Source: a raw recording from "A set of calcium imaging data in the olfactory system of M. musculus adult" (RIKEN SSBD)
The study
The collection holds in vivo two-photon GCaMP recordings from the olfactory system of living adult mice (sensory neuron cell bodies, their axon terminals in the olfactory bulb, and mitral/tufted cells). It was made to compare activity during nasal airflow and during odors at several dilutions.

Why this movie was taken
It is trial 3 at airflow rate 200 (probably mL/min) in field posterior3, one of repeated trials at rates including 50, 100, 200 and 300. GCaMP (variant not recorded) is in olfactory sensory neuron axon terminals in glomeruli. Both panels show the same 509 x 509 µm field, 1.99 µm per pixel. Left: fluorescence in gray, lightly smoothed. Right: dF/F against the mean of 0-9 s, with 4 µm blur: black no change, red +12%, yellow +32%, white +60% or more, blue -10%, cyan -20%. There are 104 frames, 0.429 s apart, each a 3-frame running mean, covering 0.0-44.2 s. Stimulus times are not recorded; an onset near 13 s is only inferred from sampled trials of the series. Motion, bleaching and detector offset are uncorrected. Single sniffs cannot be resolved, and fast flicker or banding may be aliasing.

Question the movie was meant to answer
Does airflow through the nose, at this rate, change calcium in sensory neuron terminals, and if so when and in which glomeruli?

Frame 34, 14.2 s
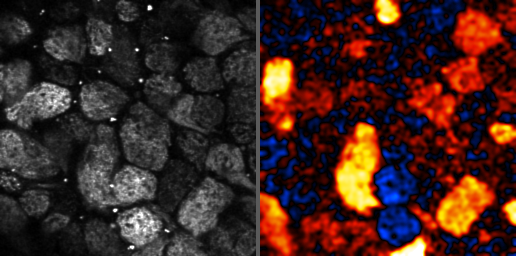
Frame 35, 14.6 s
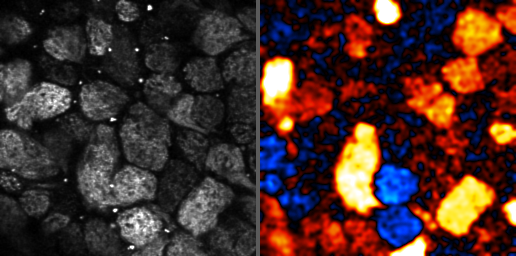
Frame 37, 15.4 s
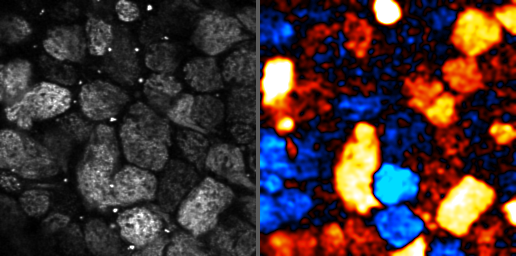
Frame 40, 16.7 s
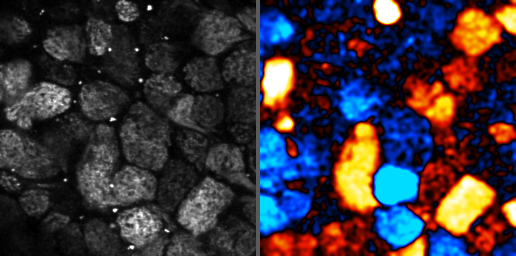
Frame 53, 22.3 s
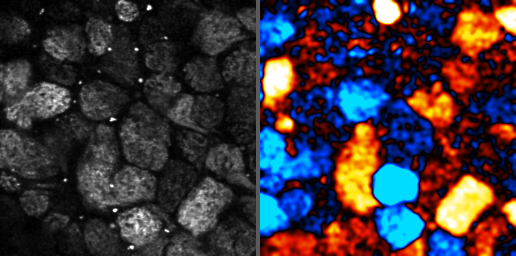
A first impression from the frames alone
Calcium drops below baseline only when the common drive ends. Seen: this glomerulus rises weakly just after onset (14.2-15.4 s) and stays near background through the sustained phase. At 24.5-24.9 s, when excitation collapses elsewhere, it swings to a loss of about 13%, and it is still somewhat reduced near 30 s. The large central glomerulus also deepens and the bright left one darkens at its rim at the same time. Inference: fast excitation may have been masking a slower suppression, which shows once the drive stops; a true offset-triggered inhibition or reduced breathing-driven firing could look the same. If every glomerulus sums fast excitation and slow suppression in its own ratio, that could also explain the lower-left reversal and the pause in the elongated glomerulus. Small losses at nearby specks leave tissue shift as a partial alternative.

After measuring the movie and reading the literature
Airflow excites and suppresses the same glomerulus
In two of 27 patches of smell-nerve endings in one mouse bulb field, calcium stays near or slightly above baseline during strong nasal airflow and drops below it when the air stops, but is already below baseline during weak airflow.

What could not be tested comes first: flow was not recorded, its duration was not varied, and nothing was blocked, so the cause and site of the drop are unknown. A simple model with one fixed mixture of excitation and suppression failed at low flow.

The observation itself holds. Terminals of smell neurons in a small oval glomerulus brighten by 16% as airflow starts, return to baseline while it continues, and fall to -25% at 25.3 s as excitation collapses elsewhere, recovering by about 33 s. Unregistered frames give the same step, lateral shift at that moment is 0.04 pixel, and all 21 small blocks of the glomerulus show both rise and dip at 200. The running mean could blur the step but not create a dip lasting seconds. Exact depth depends on an unknown detector offset.

The dip occurs in 4 of 4 trials at 200 or 300 and 0 of 2 at 100 or 50. The weak-flow trials are the useful ones. If excitation hides suppression, weaker air should reveal it while air is on, and it does: sustained level is +6% at 300, within 2% of zero at 200, -14% at 100 and -16% at 50. An inhibition started only by the end of flow does not predict this. Own-excitation adaptation fits strong flow almost equally well, but poorly at 50, where the oval hardly rises.

How general is it? Of 27 patches, 12 are excited at onset at 200, 3 of these undershoot, and 2 also show suppression during weak flow. The second of the two does rise at low flow, so adaptation remains possible there. Of 10 patches suppressed at 200, 7 are less suppressed at 50 than at 300; suppression usually grows with flow, which weakens the idea of one shared suppression saturated at low flow. The 300 dip includes some background fall, and the 50 trial drifts before onset.

I favour two opposing airflow effects meeting in these two patches, at about 0.65. That the same axons carry both is inferred; overlap in depth remains possible. The reader's version for every glomerulus is not supported.

The record has no paper text. The likely source, Iwata 2017, could not be read and its Fig. 1D may show this field. The nearest opened paper, PMC8059884, reports biphasic input to glomeruli during odor. What is left as new is the dependence of sign on airflow rate. Next: repeat the rate series with recorded flow and varied duration, and image cell bodies in the nose to tell peripheral from bulbar suppression.

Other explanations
1. Adaptation or after-suppression from the glomerulus's own excitation. For: excitation minus its leaky integral fits 200/300 almost as well (R2 0.90-0.96). Against: 0.75-0.83 at 100 and 0.31-0.54 at 50, where suppression follows little rise (oval onset +0.03 to +0.10). The second patch does rise at low flow (+0.12 to +0.19), so for it this rival is not excluded. About 0.2.
2. Suppression triggered by flow offset. For: timing at 200/300. Against: no dip at offset in 2 of 2 weak-flow trials and suppression already during flow. A trigger that needs strong prior excitation is untested. About 0.1.
3. Tissue shift, defocus or processing. Against: 4 of 4 strong-flow trials, unregistered data agree, lateral shift at offset tiny at 200. For: falling ring and 0.18 px shift at 300. Below 0.05 at 200; may enlarge the 300 dip.
4. Two axon groups overlapping in depth, or out-of-focus light. For: core and rim differ at 300. Against: 21 of 21 blocks carry both signs at 200; but block patterns do not repeat between trials (correlations -0.16 to 0.44), so fine separation is not testable. About 0.15, overlapping with the main explanation.
5. Source of suppression (less spontaneous or breathing-driven firing, removal of ambient odor, inhibitory odor traces in the air, presynaptic inhibition in the bulb): not separable here.

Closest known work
Nearest opened: PMC8059884 (passages read). Glutamate input to mitral/tufted dendrites during odor, pure suppression in 7.2% and biphasic excitation plus suppression in 3.5% of glomerulus-odor pairs. Same: both signs at the input stage of one glomerulus. Differs: odors, glutamate sensor, no airflow-rate series.
PMC13116878 (passages read): basal glomerular activity depends on OSN spiking and airflow; cites airflow responses of OSN axons in about 50% of glomeruli and says basal activity permits graded decreases. Differs: no flow steps or undershoot in passages read.
PMC7335155 (passages read): odor antagonism in OSN axons and somata; inhibitory responses easier to detect in glomeruli; lists McGann 2005 on intra- but not interglomerular presynaptic inhibition. Differs: odors, constant 100 mL/min.
PMC3027679 (abstract in search only, a check, not opened): flow rate reshapes bulb odor responses in rats.
Left as new: sign during airflow depending on flow rate in OSN terminals, with a drop at the end of strong flow.

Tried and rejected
Excitation alone or suppression alone. One fixed weighting for all rates. Lateral motion and registration artefact at 200. 'Suppression is saturated at the lowest flow': true for only 3 of 10 suppressed patches. 'Every glomerulus sums both': of 27 patches 12 rise at onset at 200, 3 of these later fall below -0.06, and 2 of those 3 are also below -0.06 during flow at both 100 and 50; the third (x=60, y=220) is not suppressed at 50. Reader's extensions: the elongated glomerulus dips to +0.14 after offset at 300 and returns to +0.27, compatible but untested; the lower-left reversal was not tested separately. The reader's 'deepening' of the large central glomerulus is small (-0.06 to -0.08). Spatial separation inside the oval: patterns not repeatable, so no answer. No matching report found in the searches run.

